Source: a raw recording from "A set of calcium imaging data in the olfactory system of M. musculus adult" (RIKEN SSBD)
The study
In vivo two-photon GCaMP imaging (Olympus FV1000) of the adult mouse olfactory system, covering sensory neuron cell bodies, their axon terminals in glomeruli, and mitral/tufted cells. The collection was made to compare activity during nasal airflow (natural breathing, artificial sniffing or continuous flow) and during odors at several dilutions.

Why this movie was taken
It is one trial (field anterior1, rate 50, probably mL/min, trial 4) of a series with repeated trials at airflow rates including 50, 100, 200 and 300. It shows mitral/tufted cell dendrites in olfactory bulb glomeruli; the GCaMP variant is not recorded. Both panels show the same 509 x 509 µm field (1.99 µm per pixel). Left: GCaMP fluorescence in gray, fixed contrast, lightly smoothed. Right: dF/F against the 0-9 s mean, blurred by 4 µm: black no change, red +30%, yellow +80%, white +150% or more, blue -25%, cyan -50%. There are 104 frames, 0.429 s apart, each a 3-frame running mean, from 0.0 to 44.2 s. Airflow times are not recorded; onset near 13 s is only inferred from other sampled trials, and the end is unknown. Motion and bleaching are uncorrected, the detector offset is not subtracted, and single sniffs cannot be resolved; fast flicker or banding may be aliasing.

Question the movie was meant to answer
Does fluorescence in the glomeruli change during nasal airflow at this rate, and if so where, when and in which direction?

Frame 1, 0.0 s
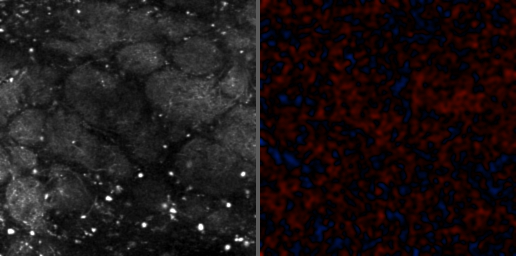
Mitral and tufted cells of the olfactory bulb send their apical dendrites into glomeruli, where each tuft branches among the axon terminals of sensory neurons that express a single odorant receptor. Here the GCaMP-filled tufts form rounded, finely textured domains, from about 45 µm across in the smallest to about 150 µm in the largest. The dark seams between them are probably periglomerular cells, glia and vessels with little indicator. The compact bright spots among the glomeruli could be labelled somata, cut processes or autofluorescent deposits; one frame cannot tell.

Sensory axons release glutamate onto these tufts directly and through external tufted cells, and the resulting depolarization lets calcium in. Periglomerular and short-axon cells oppose this with inhibition. In other work, many olfactory sensory neurons also respond to the mechanical force of air, so flow without added odor could excite some glomeruli and, through lateral inhibition or reduced tonic firing, lower calcium in others. The trial tests this at a low flow rate.

For now the tufts appear to be at resting calcium, before the inferred airflow. Dim resting GCaMP already differs between glomeruli, which may reflect expression or tuft density as much as activity. The whole field lies about 2% above its baseline mean, which mostly ignores glomerular borders and fits a start-up effect; only a small glomerulus near the left edge is already slightly below its own baseline.

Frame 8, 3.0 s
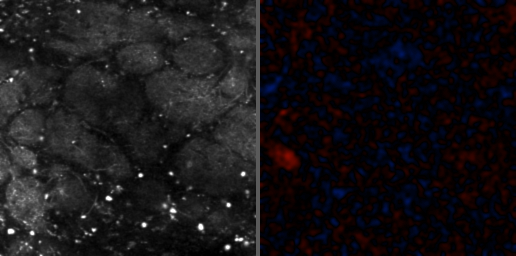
Before the inferred airflow, single glomeruli are already changing their calcium independently, so the resting bulb is not silent. The tuft in a small glomerulus near the left edge sits about 5% below its baseline until about 1.7 s, then rises to roughly +10% by 2.6-3.0 s. A small, bright glomerulus on the opposite side is elevated by about 5% until 2.6 s and then returns to baseline. Of two neighbouring glomeruli in the upper field, the round one dips by about 3% around 2.1 s and the oval one by 3.0 s.

Each change fills one glomerulus, as expected if its mitral and tufted cells share input and are coupled. Spontaneous receptor input, external tufted bursting or aliased breathing could drive the rises; the dips may reflect periglomerular inhibition or simply less excitation.

The faint elevation of the whole field is gone by 0.9 s, which favours a start-up or bleaching effect over shared activity.

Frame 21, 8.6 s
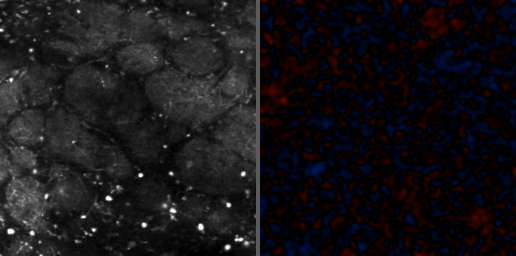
The resting glomeruli keep fluctuating independently, with no field-wide rise before the inferred airflow. The small left glomerulus loses its elevation by 3.9 s, is raised again at 4.7 s, returns near baseline by 6.0 s, falls below it at 6.9 s and recovers by 8.6 s. Such repeated swings suggest intermittent bursting of its tufted cells or fluctuating receptor input, though aliased breathing remains possible.

Its neighbours follow other schedules. The small, bright glomerulus on the opposite side dips at 3.9 s; the upper oval and round pair are weakly raised then and weakly lowered at 6.9 s, the round one staying low to 8.6 s. This pair may share drive or inhibition, but the changes are barely above noise.

Because the reference is the mean of this same period, a dip can simply be the trough between bursts, so the inhibition suggested earlier is not required. A narrow, slanting decrease near the left edge from 3.0 to 4.7 s does not fill a glomerulus and probably reflects a vessel or slight tissue movement.

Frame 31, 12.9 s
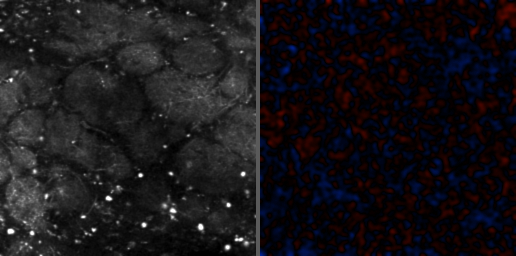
Up to the inferred airflow onset, the bulb still shows only separate, glomerulus-sized calcium fluctuations, which sets the background any airflow response must exceed. They are small, mostly within about 10% of baseline. The small left glomerulus is active again, raised from 11.2 to 12.0 s but near baseline by 12.9 s, so its bursts are brief and recurrent. Dimmer glomeruli have joined in: one in the lower centre is faintly raised at 9.0-9.9 s, and one in the lower right is raised from 8.6 to about 10.7 s, then falls below baseline by 12.0 s. A domain in the upper right corner rises at 10.3 s, reaches about +12% at 10.7 s and then weakens.

The round upper glomerulus stays low by about 2-5% throughout, too long for a single trough between brief bursts; reduced tonic drive, sustained inhibition or slow focus drift could explain it. A larger glomerulus in the lower left is low by about 5% at 12.0-12.9 s. Lateral inhibition from its active small neighbour is possible, but one coincidence cannot show it.

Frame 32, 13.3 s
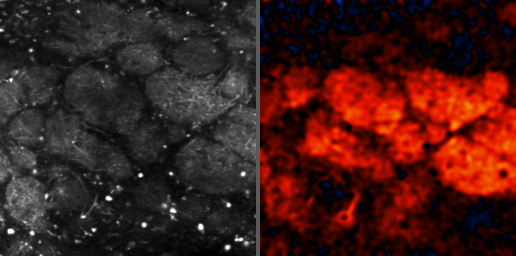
Many glomeruli are now excited almost together, and this is the first field-wide response in the trial. The mitral/tufted tufts across the middle band rise by roughly 20-40% between 12.9 and 13.3 s, with fine dendrites in the large right-hand glomeruli brightening. The step falls in the same frame in the three other trials at this rate, so it is locked to the stimulus protocol, and a shared breath that happened to come now is unlikely. Mechanosensitive receptor axons could be releasing glutamate, amplified by external tufted cells; residual odor in the air stream cannot be excluded. Dark seams and glomerular borders argue against movement.

The response is selective: several glomeruli along the left edge rise only weakly. The upper oval and round glomeruli and the top of the field stay near baseline, but the top may be scanned before activity begins, so its silence is provisional, and the running mean dilutes this first step to about a third.

Below the main group, a compact cell body or cut process and its attached neurite also rise, probably a tufted or periglomerular cell. Most bright spots do not, fitting autofluorescent deposits or detector saturation. No new inhibition is evident.

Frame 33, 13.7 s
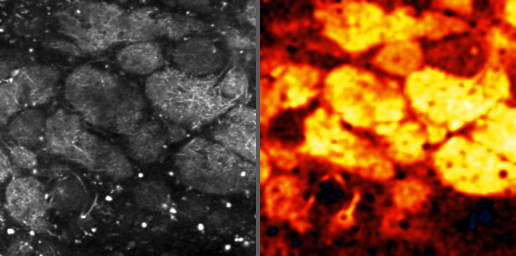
Airflow-timed excitation has now recruited most of the imaged glomeruli, with mitral/tufted tufts across the middle band at about +60-95%, roughly three times their first step. The running mean would spread even an abrupt step over three frames in just this way, so this growth need not mean slow recruitment. The large top glomeruli have joined at about +70%, which suggests that their earlier silence reflected scan timing rather than a later response.

Real selectivity remains. The upper oval glomerulus rises moderately, to about +50%, and its round neighbour only to about +20%, while the round glomerulus beside the active left one gains less than 10% and another in the lower left stays at baseline, although fine processes at the latter's rim brighten by about 50%. Since adjacent glomeruli differ sharply, their receptor inputs probably differ in sensitivity to airflow or residual odor; local periglomerular inhibition could also hold the weak ones down, but no clear drop below baseline shows it. The weak rise in the seams may be periglomerular neurites or out-of-focus light from the tufts.

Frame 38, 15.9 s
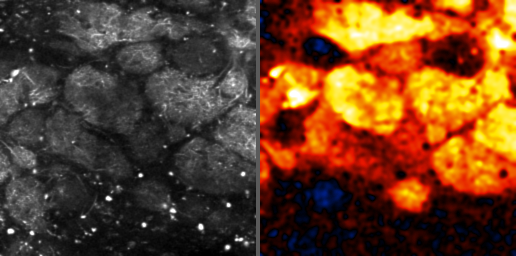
Calcium in most mitral/tufted tufts peaks at about 14.2-14.6 s, exceeding +150% in parts of several, then falls at glomerulus-specific rates. The long middle-left glomerular group drops to roughly +25-40% by 15.9 s, whereas the large central and top glomeruli remain at about +80-95% and a small lower-centre one, strongest around 14.6-15.0 s, is still near +55%. Such differences probably reflect how long receptor input and external tufted bursting last against feedback inhibition.

Suppression now appears, but it is weak and follows the excitation. The lower-left glomerulus with active rim processes slips below baseline only from about 14.6 s and reaches about -7% by 15.9 s. A dim, flat domain below the large top glomerulus first rises to about +40% with its neighbours, perhaps partly through their out-of-focus light, then falls fast and is slightly below baseline by 15.9 s. These local falls argue against bleaching and fit lateral inhibition or lost tonic drive. Odor work that imaged glutamate and calcium together found that mitral/tufted suppression nearly always came with less glutamate input (PMC8059884), which favours lost drive.

The rim processes and nearby cell-like structure peak around 14.2 s and fade as the interior dips; they might be inhibitory, but their identity is unproven. The round upper glomerulus responds briefly, to only about +50%.

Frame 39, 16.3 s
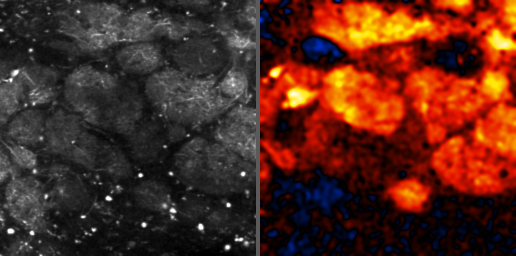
Calcium is now falling together in nearly all the excited tufts, which points to a shared loss of drive. The large central glomerulus drops from about +80% to +50%, its right-hand neighbour falls as far, and the long middle-left group is down to +10-20%. The same fall comes at the same time in the other trials at this rate, so a chance breath is an unlikely cause. In trials of this field at stronger flow, excitation lasts until about 23-24 s, so airflow probably still continues here. Receptor adaptation or mounting feedback inhibition is therefore likelier than the end of airflow, provided the airflow period is the same. GCaMP's slow decay and the running mean hide how abruptly firing fell.

The decline is not uniform, arguing against defocus or bleaching: the small glomerulus left of the central one keeps a core near +100%, and the lower-centre one fades less, to about +45%. Their input or tufted bursting probably lasts longer.

Suppression now outlines the flat domain below the large top glomerulus, at about -10%, while the lower-left dip holds near -7%. The round upper glomerulus returns to baseline with patches below it, but it was low before airflow too, so this may be a return rather than new inhibition.

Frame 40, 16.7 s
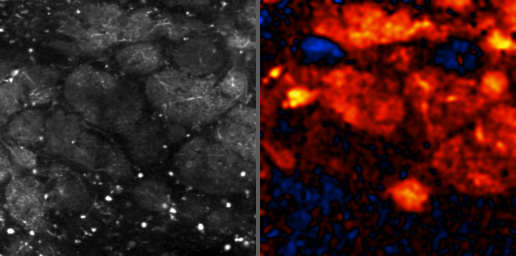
Calcium keeps falling across the excited tufts at about the same pace, and the decline now separates individual processes from the surrounding tuft. The large central glomerulus drops from about +50% to +25%, and the large right-hand glomeruli reach about +20-30%, while several short segments within them stay near +40-50%, and a thin process running down between two glomeruli remains visible. These may be thick dendrites, which clear calcium more slowly because of their lower surface-to-volume ratio, or branches of cells still firing. The small glomerulus left of the central one is now clearly fading too, from about +80% to +50%, and only the lower-centre one barely changes, so its longer activity stands out.

The round upper glomerulus now falls below baseline across much of its area, by about 4% on average, sparing one small process inside it. That is no lower than before airflow, so it may still be a return to its earlier low level rather than new suppression. It deepens as its neighbours lose excitation, so delayed lateral inhibition, loss of tonic drive or fading out-of-focus light from them could each contribute. The flat domain is clearer, at about -14%.

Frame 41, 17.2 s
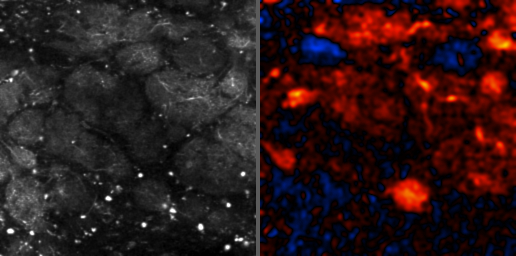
Most mitral/tufted tufts are now close to baseline, so the shared excitation is nearly over. The large central glomerulus falls from about +25% to +10%, the large right-hand ones to +10-15%, and the top ones from about +35% to +20%. The small glomerulus left of the central one continues down to about +30%, with a core near +45%, so its persistence was a delay; the lower-centre one alone barely changes, at about +35%.

Two short segments in the right-hand glomerulus hold near +35-50% while the surrounding tuft falls by about a third. Slow clearance in thick dendrites or continued calcium entry into a few cells could explain this; the thin process below them is fading.

The flat domain below the top glomerulus, at about -16%, and the round upper glomerulus, at about -6%, stay suppressed and deepen only slightly as their neighbours fade. That makes loss of stray light a minor cause and fits inhibition or lost tonic input that outlasts the excitation. The small left-edge glomerulus holds at about +20%, the slow tail of its own share of the response.

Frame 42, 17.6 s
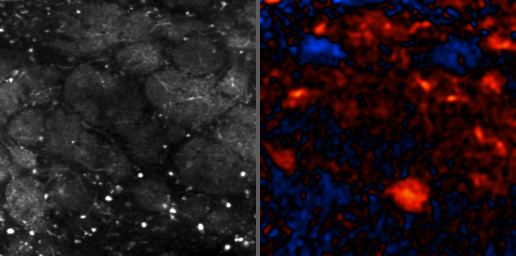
The shared excitation has almost gone from the mitral/tufted tufts, and the remaining fall is slowing as calcium nears rest. The large central glomerulus is down to about +5%, the top ones to roughly +10%. Calcium in the central one has roughly halved with each recent frame, as expected if drive has largely stopped and the cells and GCaMP are relaxing, so strong ongoing inhibition is not needed there. The long middle-left group now lies at or faintly below baseline; this could be a small after-inhibition, but it is close to noise.

Activity persists in few places. In the small glomerulus left of the central one, the signal shrinks to a compact core near +35%, while short segments in the right-hand glomeruli still hold about +30-40%, from slow clearance or continued calcium entry into individual cells. The lower-centre glomerulus fades only slightly, to about +30%, so its prolonged input or bursting continues.

The flat domain below the top glomerulus stays near -16% and the round upper one near -7%: their suppression is outlasting the excitation.

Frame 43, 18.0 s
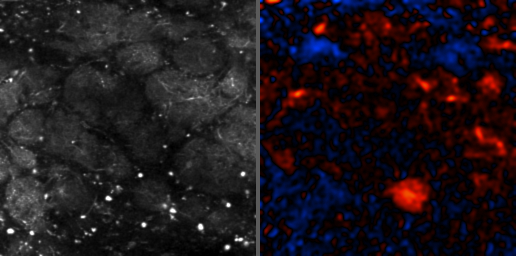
The shared response is now little more than a residual tail. The tufts of the top glomeruli ease to about +5%, the central glomerulus is close to baseline, and the upper oval one is reaching it too. These small steps fit cells relaxing to rest after drive has stopped, with no second wave of excitation so far.

The process-level signals decay more slowly than the tufts. In one right-hand glomerulus, two segments at about +20-25% now appear joined by a thin bridge, so they probably belong to one bent dendrite of a single mitral or tufted cell; segments in the glomerulus above hold about +25-30%. The tissue has moved sideways by only about 0.5 µm, too little to create these signals, and segments in the same places outlast the tufts in other trials at this rate. Slow clearance or continued calcium entry is therefore likelier than sideways movement, although a small depth change locked to the airflow could contribute.

The lower-centre glomerulus loses only a little, still near +30%. The flat domain below the top glomerulus stays near -15% and the round upper one near -8%. The small left-edge glomerulus is fading.

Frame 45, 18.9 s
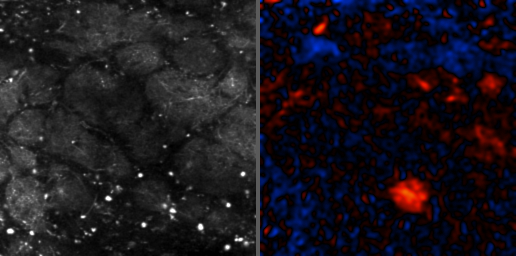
The shared excitation is essentially over, and the longer-lasting activity is now shutting down at different rates. The bent dendrite in the right-hand glomerulus falls from about +20-25% to +12%, blending into its weakly raised tuft, so its calcium is clearing or any continued entry has waned. Short segments in the glomerulus above stay somewhat higher, at about +15-25%, and the compact core left of the central glomerulus drops to roughly +15%.

The lower-centre glomerulus still holds about +30% across its whole tuft, and it does so in the other trials at this rate too. With its neighbours at rest, slow GCaMP decay alone is unlikely, so its mitral/tufted cells probably receive prolonged input or sustain their own bursting after the shared wave.

Suppression continues: the flat domain below the top glomerulus is near -13%, and the weak decrease in the round upper glomerulus, about -8%, extends across the oval one and their seam at about -4%. Because this band ignores glomerular borders, shared inhibition or less tonic drive must be weighed against slight focus drift.

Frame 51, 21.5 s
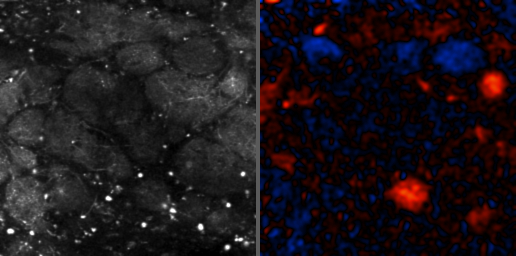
Some glomeruli now resume separate activity while suppression persists in a few places. The small, bright right-hand glomerulus holds near +13% until about 20.2 s, then climbs to roughly +30%; a dim lower-right one switches on at 20.6 s, and the small left-edge one dips to about -10% around 20.2 s before rising to +7% at 21.5 s. Glomeruli in these places also fluctuated before the response, so spontaneous receptor input or tufted-cell bursting is likelier than a second airflow wave, although slow rebound is possible.

The lower-centre glomerulus stays raised across its tuft at about +28%, strengthening the case for sustained drive.

Suppression now fills the round upper glomerulus up to its border, at about -10%, lower than at any time before airflow, while the seam beside the oval one returns to baseline. This weakens the focus-drift explanation and favours glomerulus-specific inhibition or lost tonic input. The flat domain below the top glomerulus remains low, near -12 to -15%.

Short dendritic segments outlast their fading tufts at about +10-20%, and one short process beside the flat domain still holds over +30%; slow clearance, local calcium entry or a small depth shift remain possible.

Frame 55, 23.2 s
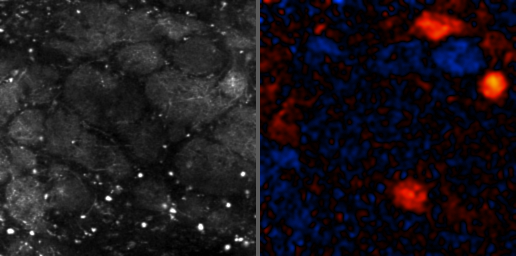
The glomeruli are now active on separate schedules, with no second shared wave. One top-row glomerulus, just above the suppressed round one, climbs gradually from baseline at 20.6 s to about +30%, while the small, bright right-hand glomerulus reaches about +45%, more in its core. Both rise more gradually than the shared onset and neither rise is consistent across the other trials at this rate, so repeated tufted-cell bursts or fluctuating receptor input are likely. The lower-right glomerulus falls silent by about 22.3 s, and the small left-edge one drops below baseline as the round one above it rises weakly, to about +7%.

The lower-centre glomerulus has begun to fade, to about +22%, so its prolonged drive may be waning. The round upper glomerulus stays near -10% without deepening as its neighbour activates, whereas the flat domain is slowly recovering, to about -9%.

Short dendritic segments in separate glomeruli fade together, along with the process beside that domain. Clearance of calcium after the shared wave could do this, as could a small depth shift.

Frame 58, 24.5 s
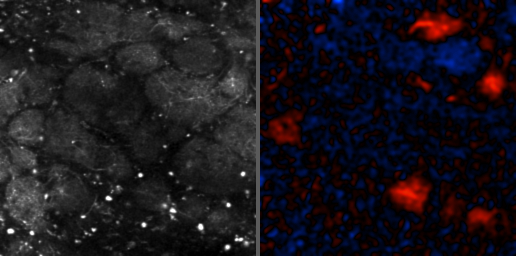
The glomeruli continue to switch on and off separately, with no returning shared response, although the end of airflow may fall in this interval: in trials of this field at stronger flow, the field-wide excitation ends at about 23-24 s. The small, bright right-hand glomerulus falls from about +45% to +25%, fastest after 24.0 s, as its tufted-cell burst or receptor input probably wanes. Activity returns in the lower right, first in one dim glomerulus and then in its neighbour, which was silent since about 22.3 s and reaches roughly +13%. The round left glomerulus keeps rising slowly, to about +10%. The lower-centre tuft holds near +20%, so its drive persists.

Suppression eases in the flat domain below the large top glomerulus, which returns near baseline by about 24.0 s, as does the small left-edge glomerulus. The round upper one stays near -9% as its top-row neighbour passes its peak; inhibition from that neighbour is therefore an unlikely main cause.

Short segments in one right-hand glomerulus sharpen slightly between 23.6 and 24.0 s, while the bent dendrite in the next stays at baseline. A common depth movement should affect both, so local calcium changes remain possible.

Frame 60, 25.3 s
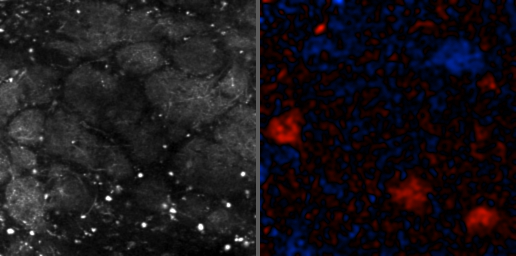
Different glomeruli now move in opposite directions: several tufts shut down while the round left glomerulus strengthens. The top-row tuft loses its elevation within about 0.9 s, from roughly +20% to near baseline, and the small, bright right-hand glomerulus falls from about +25% to +6%. These losses are faster than the top-row rise, as expected if a burst or its receptor input ends and calcium simply clears. The lower-centre tuft also weakens to about +13%, so its long drive may finally be waning.

Meanwhile the round left glomerulus, barely touched by the shared wave, climbs to about +16%. The same glomerulus rises at the same time in the other trials at this rate, and more strongly after the stronger flows, so this is probably a delayed response to airflow, such as rebound or an off-response to its end, rather than spontaneous activity. The lower-right one stays active near +16%. The small glomerulus below the round left one dips by about 4%, close to noise.

The round upper glomerulus stays near -9% after its top-row neighbour falls silent, further weakening inhibition from that neighbour as the cause. The oval one is back near baseline.

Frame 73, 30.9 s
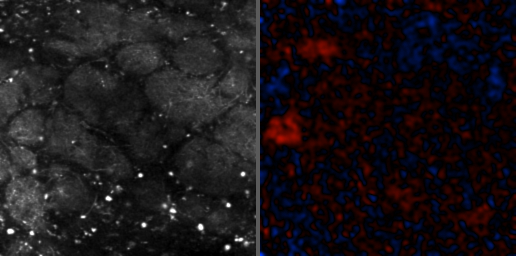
No second shared wave appears, but some glomeruli now show slow after-effects while others fluctuate on their own. The round left glomerulus peaks at about +20% near 26.6 s and eases only to +13% by 30.9 s. The flat glomerulus beneath the large top one, the domain suppressed earlier, passes above baseline from 27.5 s and reaches about +15% at 30.0 s. Both courses recur in the other trials at this rate, so they probably follow the airflow, as rebound or as renewed receptor input, and the flat glomerulus's suppression was reversible.

The small, bright right-hand glomerulus passes from its fading burst to below baseline by 26.2 s, is lowest near 27.0-27.5 s at about -14%, and then recovers by 30.0 s. Feedback inhibition or cell hyperpolarization after the burst could explain this, as could simple silence, because its baseline period included active moments.

The lower-centre tuft regains about +15% by 27.0-27.5 s after a trough near 25.7 s, then fades almost to rest by 30.9 s. The lower-right glomerulus fades over the same final period, perhaps by coincidence. The round upper glomerulus is recovering too, with only weak, patchy decreases of about 2% left.

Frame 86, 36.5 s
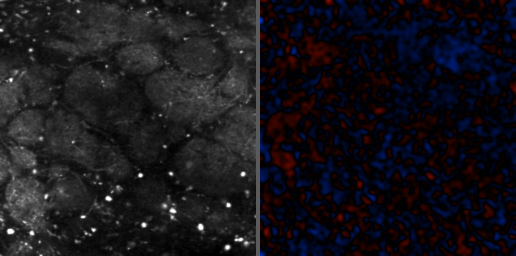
The glomeruli are drifting back toward rest at separate rates, and still no second shared response appears. The round left glomerulus holds near +13% until 32.6 s, then falls mostly between 32.6 and 34.3 s, leaving only about +5%; the input or tufted-cell bursting behind its slow rise has probably waned. As it falls, the small glomerulus below rises from about baseline to +5% around 34 s. That inverse relation could hint at lateral inhibition, but independent fluctuation is equally plausible. The flat glomerulus beneath the top one stays weakly raised.

Suppression refills the round upper glomerulus by 31.8 s, reaches only about -7 to -8% through 33.5 s, then weakens without ending. The oval one dips only faintly, while the small, bright right-hand glomerulus is low near 32 s and returns toward baseline. Such recurrence suits fluctuating inhibition or tonic drive, though slow focus drift or bleaching may contribute.

The lower-centre tuft flickers up slightly, to about +7% at 32.6 s, and then fades close to rest.

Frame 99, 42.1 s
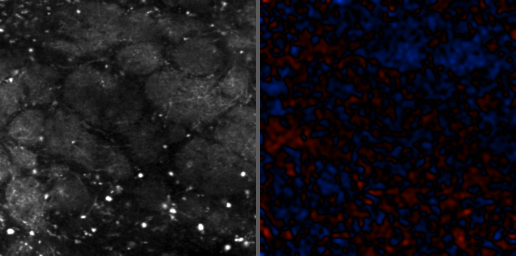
The glomeruli still fluctuate separately, with no second shared response, and the clearest change is a sudden, reversible silence in one of them. The small left-edge glomerulus is weakly raised until 37.3 s, fills with a decrease of about -10 to -13% at 38.2-39.5 s, and is near baseline by 40.3 s. Its mitral/tufted cells probably pause between bursts or receive brief inhibition. The round glomerulus above stays raised by only a few percent throughout, including while both are elevated, which weakens the lateral inhibition suggested earlier.

The flat glomerulus beneath the large top one stays active near +8-10% until 39.9 s, then fades. Two dim lower-right glomeruli are raised in turn around 38.2 and 39.1 s, and the lower-centre tuft is faintly active, at about +5%, at 39.5-40.3 s before fading by 42.1 s.

The round upper glomerulus remains low, and the oval one joins it by 41.2-42.1 s, both at about -6%. Shared loss of tonic drive or inhibition is possible, but so is slow drift or bleaching.

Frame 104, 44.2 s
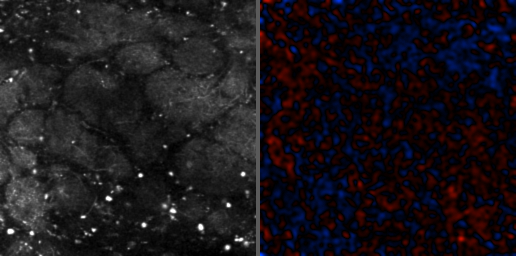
The glomeruli end the trial still fluctuating on separate schedules, with no second shared response. The small left-edge glomerulus, slightly below baseline at 42.5 s, rises from 42.9 s to about +10% at 43.3-43.8 s, then largely fades by 44.2 s, probably a brief tufted-cell burst or pulse of receptor input. The round glomerulus above hardly changes, staying at about +2-3%, so lateral inhibition between them is not supported. A dim lower-right glomerulus is briefly active at 42.5 s, and that area is weakly raised again at the end.

The oval upper glomerulus recovers most of its decrease by 42.9 s, too fast for bleaching, while the round one stays near -5%. Their shared dip was therefore temporary.

Overall, the airflow-timed response was one transient, selective, mainly excitatory wave near 13-18 s. It was followed by a long tail in the lower-centre glomerulus, weak suppression in a few glomeruli and a late rise in the round left one. The wave recurs at the same time in the other trials at this rate, but without recorded airflow times its cause remains inferred.

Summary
Each glomerulus gathers sensory axons expressing one odorant receptor. Their glutamate, boosted by external tufted cells and restrained by periglomerular inhibition, sets calcium in mitral/tufted tufts. From 0 to 12.9 s, single glomeruli fluctuated independently, mostly within about 10%. At 13.3 s, tufts across the middle band rose together by 20-40%, and by 13.7 s most glomeruli had joined. Calcium peaked at about 14.2-14.6 s, above +150% in parts of several, fell steeply from about 16 s and was mostly near baseline by 17-18 s. The lower-centre glomerulus kept a tail near +30% until about 23 s.

Suppression was weaker. The lower-left glomerulus dipped to about -7% from 14.6 s. The flat domain below the large top glomerulus first rose to about +40%, then fell to about -16% and recovered around 24 s. The round upper glomerulus responded only to about +50%, then stayed near -10% and later -5%. From about 23 s the round left glomerulus, almost untouched by the wave, rose slowly to about +20% and faded by 34 s. Other glomeruli fluctuated separately; no second shared wave appeared.

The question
Yes, within limits. Fluorescence clearly changes: most glomeruli brighten from 13.3 s, peak at 14.2-14.6 s and return close to baseline by 17.6-18.0 s. The direction is mainly upward and selective, with weak responses in the round upper and round left glomeruli and small decreases in the lower-left, flat and round upper ones, the last partly low beforehand.

Three other trials at this rate show the same onset frame, time course, lower-centre tail and late rise, so the wave is locked to the protocol and not a chance breath. In single trials at 200 and 300, the same field stays excited until about 23-24 s. If airflow lasts equally long at each rate, the early decline here is adaptation or feedback inhibition rather than the end of airflow. Airflow times are unrecorded, residual odor remains possible, and the unsubtracted offset makes the percentages too small.

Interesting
1. Processes at the rim of the lower-left glomerulus, and a nearby cell-like structure with a neurite, brightened from 13.3 s and peaked at 14.2 s, just before the interior dipped by about 7%. They could be inhibitory periglomerular cells or tufted dendrites serving neighbours. The order is clear, but a causal link is a guess. Identify the cells with a GABAergic marker, then silence them or block GABA receptors locally.

2. Suppression outlasted the shared excitation in the flat domain (to about 24 s) and the round upper glomerulus, and recurs in the other trials at this rate. This could be lasting inhibition or lost tonic input; odor work found that mitral/tufted suppression nearly always came with reduced glutamate (PMC8059884), favouring the second. I am fairly confident for the flat domain, less so for the round one. Image receptor axons and tufts together, with a structural reference channel.

3. The round left glomerulus rose from about 23 s in every trial compared, more after stronger flow, which suggests rebound or an off-response; the small left-edge and bright right-hand ones fluctuated differently in each trial and look spontaneous. That these behaviours differ is clear; their causes are not. Record flow and breathing with faster imaging, vary the airflow duration, and occlude the nostril.

